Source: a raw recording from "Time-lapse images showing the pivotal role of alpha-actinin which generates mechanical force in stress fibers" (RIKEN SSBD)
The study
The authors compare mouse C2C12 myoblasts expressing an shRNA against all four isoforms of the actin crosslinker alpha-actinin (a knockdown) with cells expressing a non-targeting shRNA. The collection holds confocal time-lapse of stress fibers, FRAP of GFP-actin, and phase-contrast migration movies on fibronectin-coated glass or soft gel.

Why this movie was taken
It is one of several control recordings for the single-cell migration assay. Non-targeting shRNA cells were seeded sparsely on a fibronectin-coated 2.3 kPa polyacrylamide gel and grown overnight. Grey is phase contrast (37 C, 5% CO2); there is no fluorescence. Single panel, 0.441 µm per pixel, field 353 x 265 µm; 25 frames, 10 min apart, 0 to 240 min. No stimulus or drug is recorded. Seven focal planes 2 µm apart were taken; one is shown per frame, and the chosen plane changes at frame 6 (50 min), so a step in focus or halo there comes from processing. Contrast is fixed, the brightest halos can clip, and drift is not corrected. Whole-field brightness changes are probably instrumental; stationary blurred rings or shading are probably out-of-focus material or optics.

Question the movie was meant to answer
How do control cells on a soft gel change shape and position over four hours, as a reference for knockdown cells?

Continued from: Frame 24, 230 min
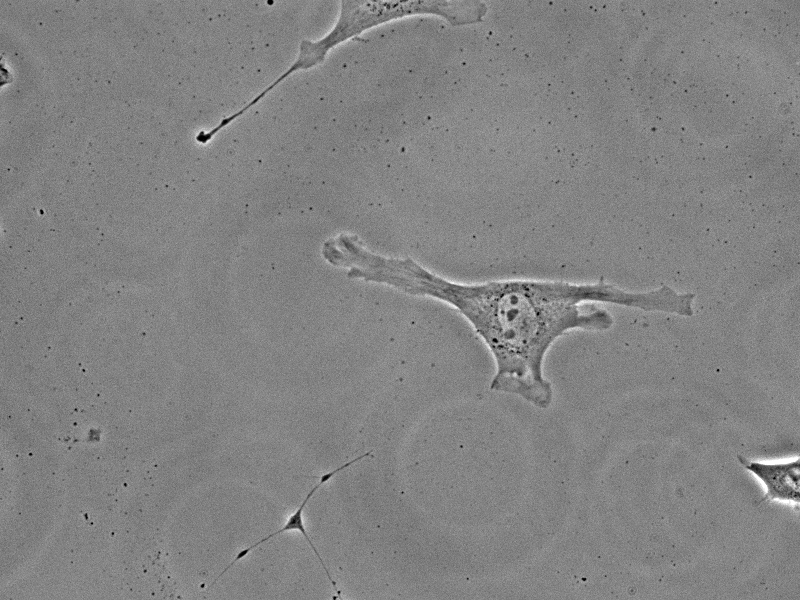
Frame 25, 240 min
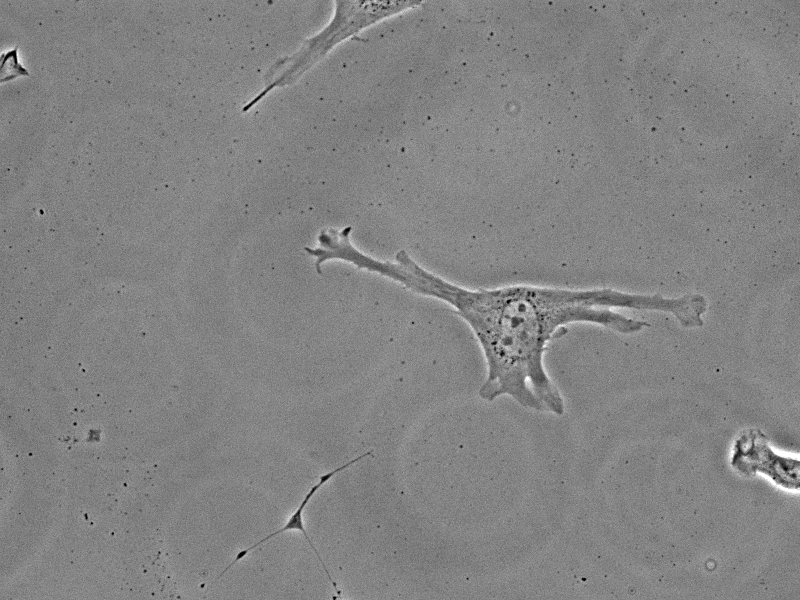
The myoblast ends the recording still pulled several ways, pushing out all its arms at once as its body settles a little more toward the lower flank. The short arm beside the front stalk grows fastest, about 16 µm, into a tapered process, while the stalk tip gains about 6 µm and spreads into a fan. The lower lobe's corners move apart by about 5 and 8 µm and a slit opens between them, probably as thin membrane gives way under tension. The former tail reaches about 7 µm farther, but its broad paddle withdraws to a narrow arm with pointed fingers, leaving a small side lobe. The nucleus shifts about 4 µm. By my running estimates, early frontward travel was largely cancelled by the reversal, so this control cell remodels constantly with little net displacement.

The neighbour's tip recoils about 23 µm as lamella advances along it, and its other end withdraws about 27 µm. The edge cell's spike opens into a thick, ruffled front.

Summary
The myoblast moves through a contest between its ends. Actin assembly probably extends thin lamellae, adhesions to fibronectin hold their tips, and myosin II tension pulls the body toward the stronger grip and thins or recoils weaker processes. The cell began elongated, with one broad lamella. Its nucleus advanced about 20 µm frontward by 30 min as the tail re-extended. By 60 min the front processes had collapsed, leaving dense fragments probably still held on fine threads, while the former tail spread into a lamella. Balanced pulling stalled the body until about 90 min; it then reversed as front grip failed, by about 13 µm at 120 min and 23 µm at 170 min. At 140 min the cell built a sideways lobe, abandoned it, and lost that rear arm by 190 min while respreading at the old front. From 200 min three anchored arms stretched the body, which settled toward its lower flank as the nucleus turned. Neighbouring cells also extended and recoiled. Adhesion, actin and myosin are inferred; phase contrast shows only their outcome.

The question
The movie answers partly. This control cell changed shape continually, from spindle (0 min) to bipolar (60 min), side-lobed (140 min) and three-armed (210 and 240 min), without holding one front. Its nucleus was farthest from its start, about 28 µm, at 80 min and ended about 15 µm away, roughly a tenth of the cell's initial length, although its ten-minute steps total about 85 µm. Background specks stay within about 0.2 µm, so drift contributes little. The movie therefore shows strong remodelling with low persistence. Another control cell on the same gel behaved alike: its nucleus went out about 48 µm by 120 min and came back to about 22 µm from its start. Two further control cells divided during recording. This is too few to give the control population's range, and the movie shows no knockdown or stiffness effect.

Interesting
1. Processes often regrew to sites where earlier tips or fragments had remained (70–90, 150–170 and 230 min). Fine threads joined some of these fragments to the cell (front clump 110–150 min, tail fragment 150 min), which favours tethers ending on surviving adhesions. Deposited matrix could add to this: MDCK cells leave fibronectin and laminin footprints that draw them back over visited ground (PMC8257581). I am fairly sure of the pattern and the tethers, not of what guides regrowth. Imaging paxillin and membrane markers every few seconds, with traction maps, would separate these.

2. The nucleus turned by about 95°, from lying along the cell axis to standing across it, almost all of it steadily after 160 min as the lower sheet and lobe formed. The nucleus of the other control also turned, its largest nucleolus sweeping about half a turn between 130 and 230 min, so rotation is not peculiar to this cell. Unequal pulling through actin bundles could turn it. I am confident of the rotation, less so of its cause. Lifeact and nuclear imaging, LINC-complex disruption, or laser-cutting one arm would test this.

3. The branched thread persisted without a visible nucleus while its swellings moved and its node became triangular. It may be a remnant retaining contractile or mobile contents, or a process of an unseen cell. I am unsure which. DNA and membrane dyes, longer imaging and blebbistatin would help.

